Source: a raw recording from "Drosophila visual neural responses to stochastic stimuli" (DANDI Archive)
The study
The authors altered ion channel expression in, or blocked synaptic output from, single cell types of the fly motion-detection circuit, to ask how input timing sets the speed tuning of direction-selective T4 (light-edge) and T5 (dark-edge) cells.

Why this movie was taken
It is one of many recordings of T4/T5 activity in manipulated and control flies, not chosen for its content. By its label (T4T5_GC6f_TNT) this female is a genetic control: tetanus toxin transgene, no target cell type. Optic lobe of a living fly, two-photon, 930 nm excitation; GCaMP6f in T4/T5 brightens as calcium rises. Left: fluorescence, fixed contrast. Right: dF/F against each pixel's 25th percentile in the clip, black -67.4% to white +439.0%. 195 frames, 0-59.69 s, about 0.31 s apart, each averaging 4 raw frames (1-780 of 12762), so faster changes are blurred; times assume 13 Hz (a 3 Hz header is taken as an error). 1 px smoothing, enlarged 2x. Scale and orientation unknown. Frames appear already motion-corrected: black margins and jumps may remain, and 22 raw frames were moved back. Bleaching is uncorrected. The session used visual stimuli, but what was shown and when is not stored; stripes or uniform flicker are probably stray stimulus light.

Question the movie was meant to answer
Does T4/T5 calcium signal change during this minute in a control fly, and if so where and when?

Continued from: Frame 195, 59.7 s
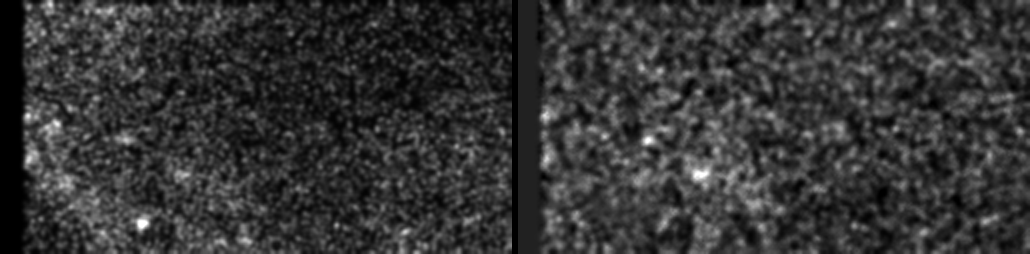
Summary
T4 and T5 neurons compare differently timed inputs from neighbouring points of the eye. In other work T4 answers moving light edges and T5 dark edges (PMC5582866), and GCaMP6f reports their calcium here. In this control, tetanus toxin has no target cell type, so the inputs should still work. The T4/T5 processes were mostly near rest but entered brief activations about 10-13 s apart, each lasting about 2-3 s. At 10.5-12.9 s calcium rose beside the curved band, then in groups progressively farther out, along a bent course. A weaker activation at 23.1-25.5 s followed a similar order. At 33.5-36.0 s the order reversed, from the far margin toward the band, and 45.8-48.6 s repeated this weakly. A fifth began beside the band at 59.1-59.7 s. The front moved on from each site within about a second. A uniform background, probably stray stimulus light, rose during the first, third and fifth and fell during the second and fourth. Light and dark edges alternately crossing a retinotopic map, in two opposite directions, are the likeliest cause.

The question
Yes: T4/T5 calcium changes in four brief episodes, plus a fifth onset. A weaker rise toward the far margin also opens the recording (0.3-0.9 s), and another comes at 21.2-22.8 s. The main site is the tissue between the curved band and far margin; the band itself joins all four full episodes, at 11.1-12.0, 23.7-24.9, 34.8-35.7 and 48.0-48.6 s. Frames at 12.0-12.9, 24.0-24.6 and 34.2-35.7 s show the changes best, against quiet frames such as 30 and 55 s. The background light changes level about every 12 s, at closely matching times in two other control recordings, which supports a stimulus rather than spontaneous activity. The answer is clear for the existence, timing and order of the rises, but partial for their size and exact course, because registration cuts distort some frames. The stimulus is inferred, not recorded. T4 versus T5 is only suggested by the sign of the light change; direction tuning and any effect of toxin cannot be judged.

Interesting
1. Recruitment order reverses between the first two and next two episodes, in the band as well as in the outer group. The same columns may be driven by opposite motion, through different subtypes or weakly selective processes. Sure of the reversal, unsure of its cause. Test: align responses to recorded edge direction and label single subtypes.

2. The band and the outer group are active together in all four full episodes, and each has its own moving front. They could be two neuropils or layers sharing one retinotopic input. Sure of the pairing, less so of the anatomy. Test: add a structural marker, then map receptive fields in each region.

3. Episodes with rising light are stronger than those with falling light in the same direction: the first exceeds the second, and the third exceeds the fourth. T4 may respond more than T5 in this plane, but the rising episode always came first, so adaptation is a rival. Moderately sure of the difference, unsure of its cause. Test: interleave light and dark edges in random order, with a calcium-insensitive red reference.

